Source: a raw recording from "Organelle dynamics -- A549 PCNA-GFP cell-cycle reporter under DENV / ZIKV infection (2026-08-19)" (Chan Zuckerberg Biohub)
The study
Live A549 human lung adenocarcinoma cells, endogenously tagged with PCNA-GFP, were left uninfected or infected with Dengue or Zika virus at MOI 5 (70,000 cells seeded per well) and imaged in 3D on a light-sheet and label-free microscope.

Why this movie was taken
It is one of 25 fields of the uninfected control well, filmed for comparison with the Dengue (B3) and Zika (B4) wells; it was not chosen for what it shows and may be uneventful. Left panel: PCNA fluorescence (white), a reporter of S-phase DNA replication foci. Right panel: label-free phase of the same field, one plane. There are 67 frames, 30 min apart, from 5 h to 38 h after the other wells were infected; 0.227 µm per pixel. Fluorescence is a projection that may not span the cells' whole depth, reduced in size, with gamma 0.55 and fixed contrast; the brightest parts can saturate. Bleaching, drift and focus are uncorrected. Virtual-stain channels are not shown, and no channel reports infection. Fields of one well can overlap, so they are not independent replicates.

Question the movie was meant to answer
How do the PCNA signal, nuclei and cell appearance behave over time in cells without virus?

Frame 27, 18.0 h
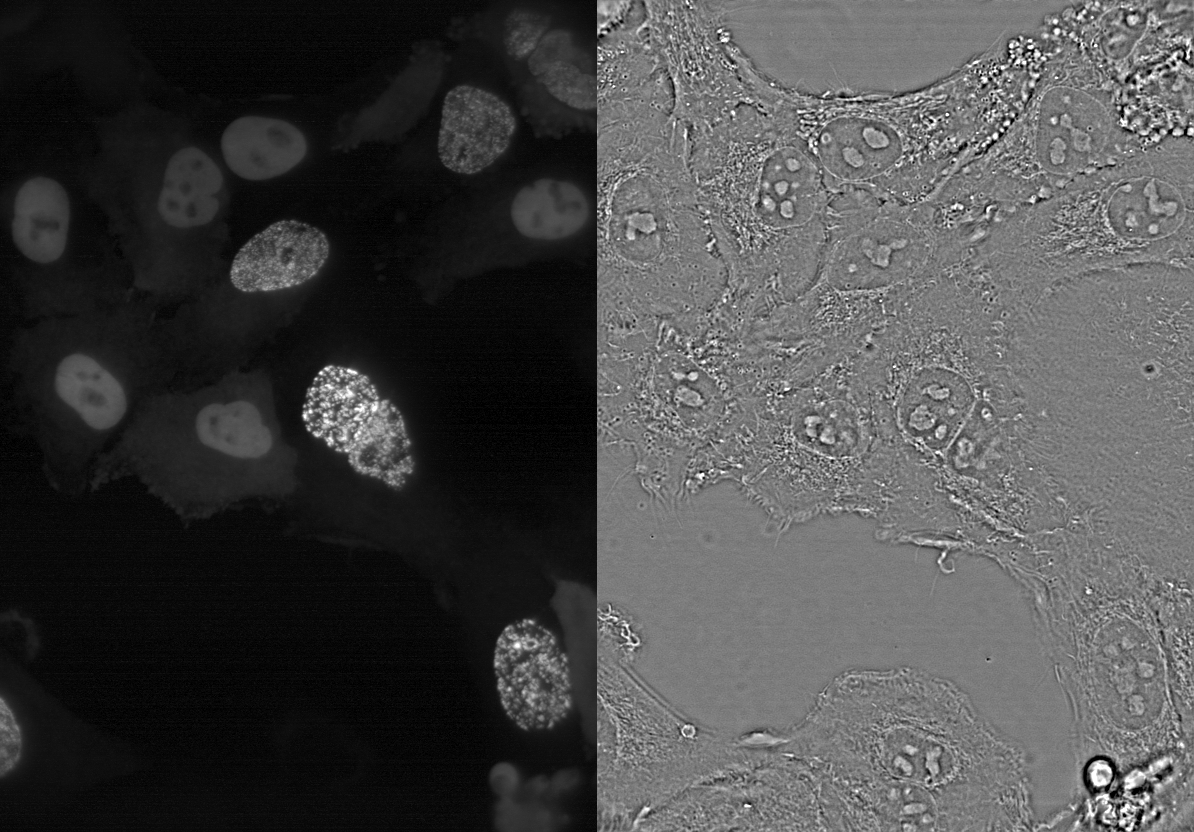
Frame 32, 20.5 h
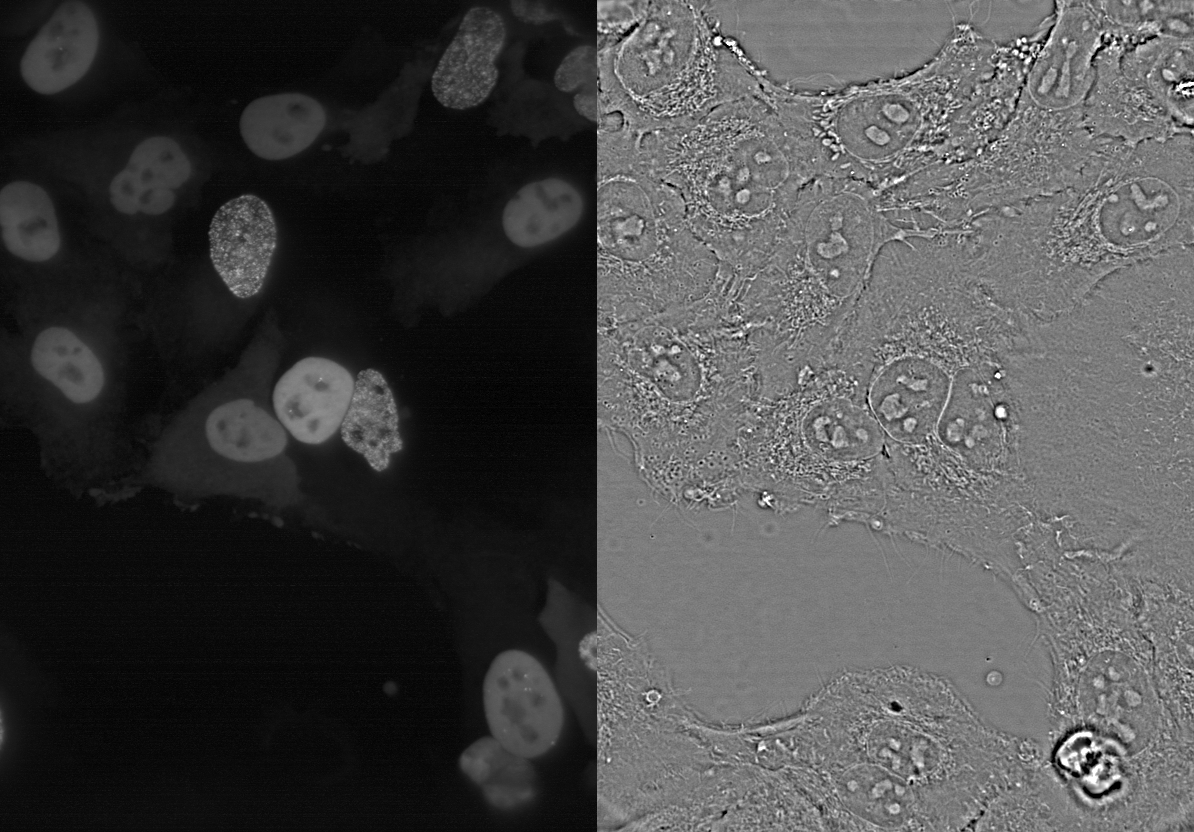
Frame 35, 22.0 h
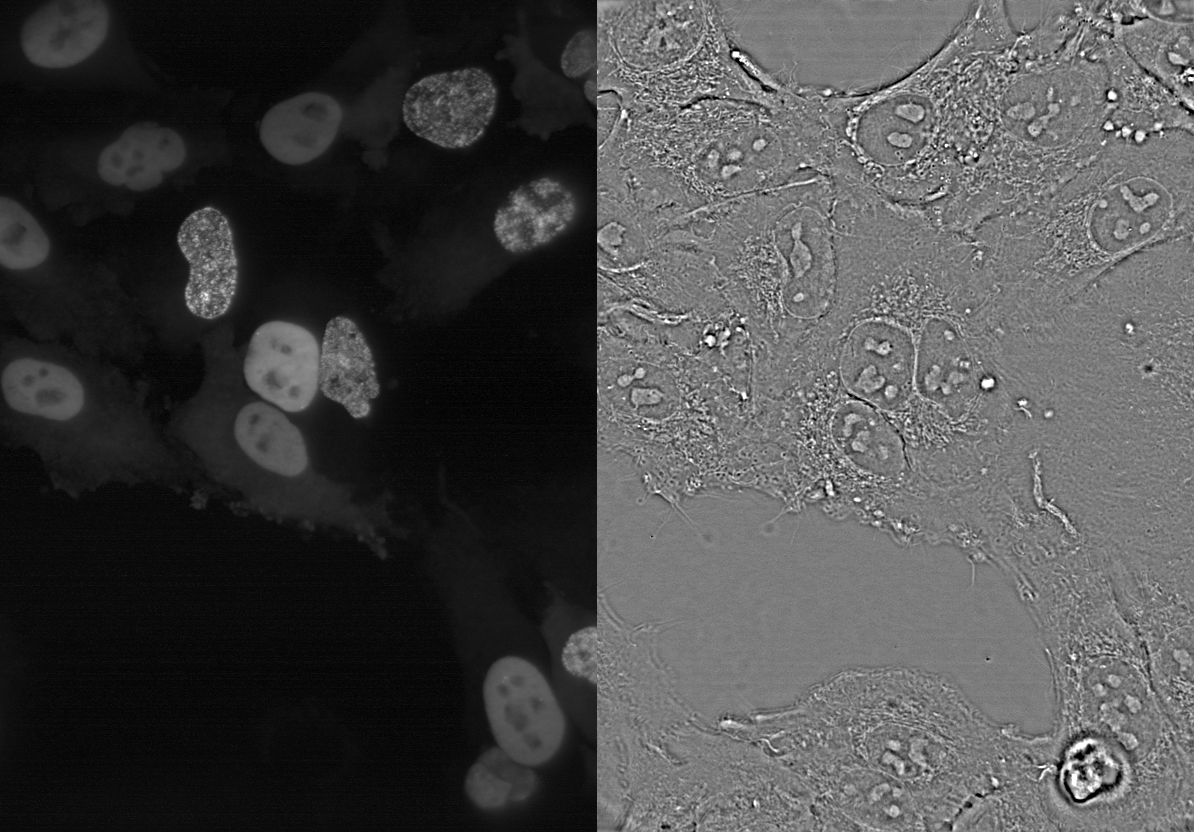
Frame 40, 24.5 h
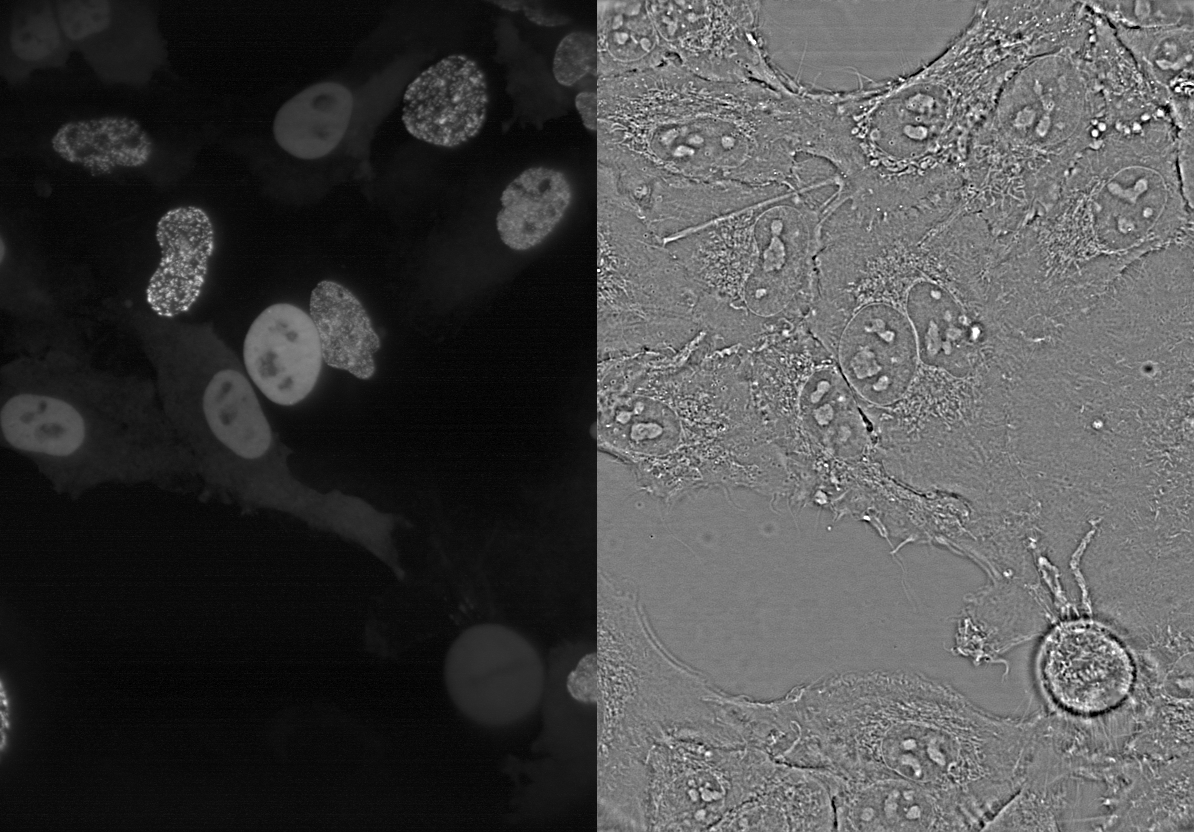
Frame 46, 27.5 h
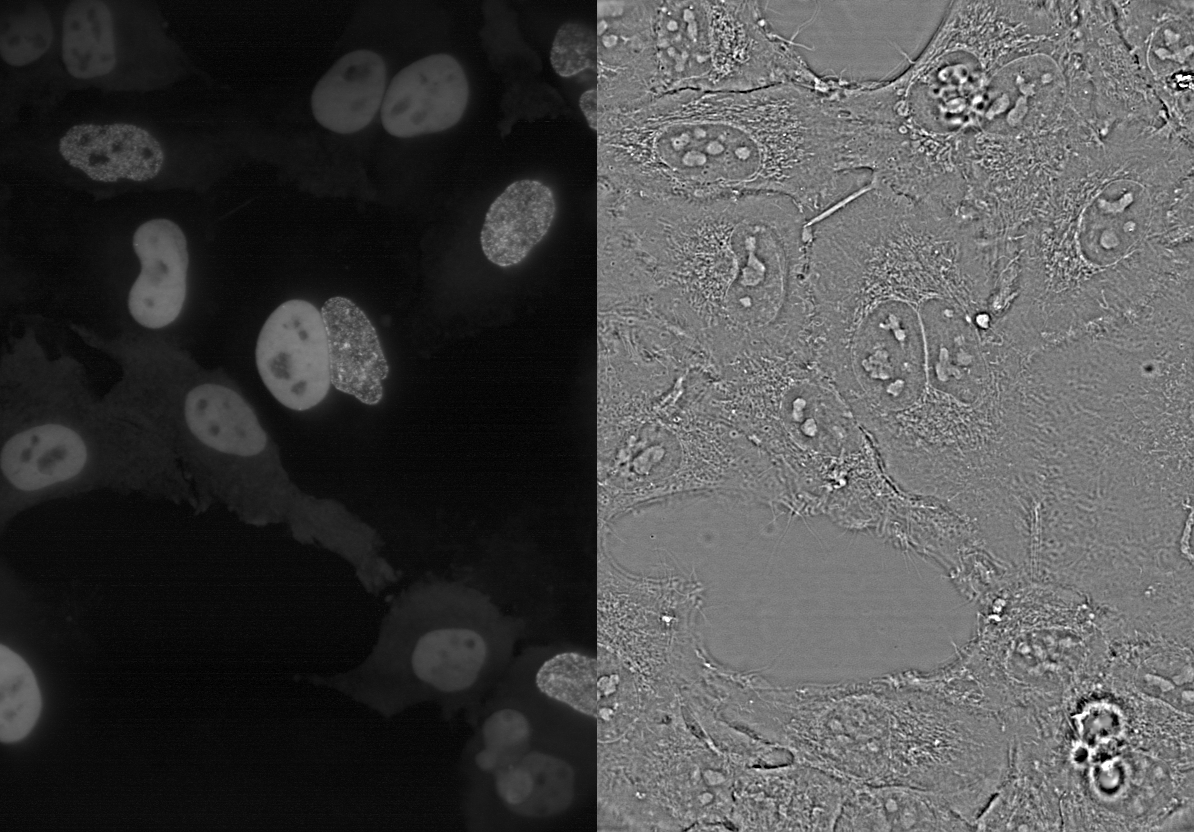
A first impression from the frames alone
Two touching nuclei may share one cytoplasm after spontaneous cell fusion, with S-phase signals holding the G2 nucleus back. Frames: a migrating G1 daughter reaches the lower central cell at about 16-18 h. From then on the two nuclei stay in contact to 38 h and turn together from side by side to stacked. Phase shows one granular zone around both, and the sharp line between them seems confined to the nuclear interface. The migrant's visible PCNA-positive cytoplasm is no longer distinct after contact. Its nucleus enters S near 16.5-17 h after a G1 of only about 5 h, then replicates for about 21 h. The lower central nucleus leaves S near 20 h, does not re-replicate and does not enter mitosis for 18 h. Known: in classic induced-fusion experiments (Rao and Johnson, 1970) S cytoplasm drove G1 nuclei into S, while G2 nuclei fused to S cells did not re-replicate and entered mitosis late. Inference: a heterokaryon would explain the persistent contact, the early S entry and the long G2 together. Against it: the probable sister also had a short G1 (about 6.5 h), faint foci may precede full contact, and no membrane is labelled. Two overlapping cells or a cell-in-cell arrangement remain possible.

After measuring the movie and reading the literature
Two unrelated cancer cells probably merge on film
In one event in an uninfected dish, a newly divided lung cancer cell crawls up to an unrelated neighbour and probably merges with it, after which the two nuclei stay pressed together for 20 hours, one still copying its DNA and the other already finished.

The tests that would prove fusion, 3D phase or a membrane marker for a lost border and photobleaching for shared cytoplasm, could not be run. The one conservation test went against simple dilution. What follows is one event, with none noticed in five other movies sampled coarsely.

A lobed G1 daughter, born at 11 h from a division that left strands between the sisters, crawls to an unrelated cell already replicating when the movie starts. Its PCNA-bright cytoplasm marks it, because the resident's cytoplasm is almost black. Between 17.0 and 17.5 h that bright area disappears (0.0250 to 0.0106) and the resident's far side brightens (0.0007 to 0.0045 at 26-34 px), staying raised. Phase then shows one granular zone around both nuclei, with a sharp line only where they touch. The pair turns through about 136 degrees in 20 h without parting. A third nucleus pressed on the same resident keeps a visible border and brighter cytoplasm, so touching alone does not give this appearance here.

Several measurements weaken the mixing evidence. The drop starts from a one-frame peak: the migrant ring read 0.0085-0.0088 at 15-16 h. Rings and boxes around the resident were as bright earlier when neighbours passed. A box to the right did not brighten, and the regional sum fell from 301 to 149 in an hour. A neighbour's withdrawing lamella and PCNA import at S entry contribute; import was measured in only one other cell, where it was slower. The projection could also superimpose two cells. I put fusion at about 65% and close overlap at about 27%.

The proposed cell-cycle effects hold only in part. Foci appear at 16.5 h and are strong at 17.0 h, while the cytoplasms still differ, so in this pair fusion probably did not start S. The resident leaves S at 20.0 h and neither replicates again nor divides for at least 18 h, while the migrant stays in S for at least 21 h. Restraint by the S partner would fit, but at least three unfused nuclei in another field went 9-12 h after S without dividing when the movie ended, and the resident was already slow. None was followed as long as 18 h. Both nuclei of one binucleate cell in field 0098 entered S together and left within a few hours of each other; one cell does not make a rule.

The record has no paper. Spontaneous cancer cell fusion is known and rare, and early replication in induced fusions is classical. What is left as new is a probable single spontaneous case in A549 with replication visible in both nuclei; its mechanism, and any mitotic restraint, are untested.

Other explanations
1. Two separate cells closely overlapping and moving together (about 27%). For: no membrane label, one phase plane, no conservation of cytoplasmic signal, no rise to the right of the pair. Against: no border beyond the nuclei, one granular zone, co-rotation, and a visible border with the touching neighbour.
2. Cell-in-cell (about 5%). Against: no vacuole or ring around the migrant nucleus, which lies beside LC.
3. PCNA import at S entry plus the withdrawal of the left neighbour's lamella explain the dimming; this can accompany rivals 1 or 2. For: the kidney-shaped nucleus's cell dims from 0.019 to 0.004 between 10.5 and 14.5 h. Against as a full account: its largest one-frame fall is about 36%, versus 58% here; but that is one comparison cell and the 58% starts from a peak.
4. Failed division of the pair: excluded for the filmed division, because LC exists before the migrant's mother divides.
5. The long G2 is ordinary slowness or arrest. For: in field 0004 at least 3 single nuclei leave S at about 26-29 h and have not divided by 38 h, 9-12 h later; the kidney-shaped nucleus leaves S near 27 h and has not divided by about 32 h, when tracking stops. Against: none was followed for 18 h, as the movies end, and about four other cells in the main movie take 3-5 h from S exit to mitosis (by eye, supplied sheets).

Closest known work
Nearest opened: PMC3605571. S/G2 embryonic stem cells fused to lymphocytes induce early DNA synthesis in the partner nucleus, which needs a shared cytoplasm; it cites Rao and Johnson 1970 for early synthesis in G1 HeLa nuclei fused to S/G2 cells. Same: an S-phase cell joined to a G1 cell. Different: fusion was induced, and here S entry precedes visible mixing. Left as new: one probable spontaneous, non-sister case in A549 with replication filmed in both nuclei.
PMC8470238 (opened): review; cancer cell fusion is rare, about 0.05-0.4% in three breast lines. No filmed replication state in the passages read.
PMC10931070 (opened): spontaneous prostate cancer-stromal fusion followed with two colours; other cell types, no PCNA in the passages read.
PMC5464964 (keyword search of text only, no match; abstract): endogenous PCNA as a cell-cycle reporter.
PMC6721583 (abstract only): asynchronous multinucleated cells.
Rao and Johnson 1970 was not opened; delayed mitosis of G2 nuclei in S/G2 fusions is recalled. Searches for A549 spontaneous fusion gave nothing relevant.

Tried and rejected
Watershed tracking merged or swapped the nuclei once they touched, so I used a two-component mixture fit seeded by hand; masks overlap early, so migrant texture in frames 26-29 may include LC foci. Mass conservation failed; the left neighbour's moving lamella confounds it but I could not separate the two.
Raw-data handling: a fluorescence projection can lay two stacked cells over each other and spread nuclear haze, and one phase plane can miss a border, so these could imitate part of the merge. The far-side rise is only a few 8-bit grey levels (roughly 10 to 15) after gamma, and the black point is unknown. Projection cannot easily create the co-rotation or the different replication patterns. The 30 min interval hides the order of events within 16.5-17.5 h.
A suspected merge in field 0077 was a G2 nucleus beside another cell, and it divided. A binucleate cell in field 0098 (1 cell) enters S in both nuclei near frame 18 and leaves near frames 52-60, a few hours apart, then divides. The Zika movie was too crowded for a useful comparison.

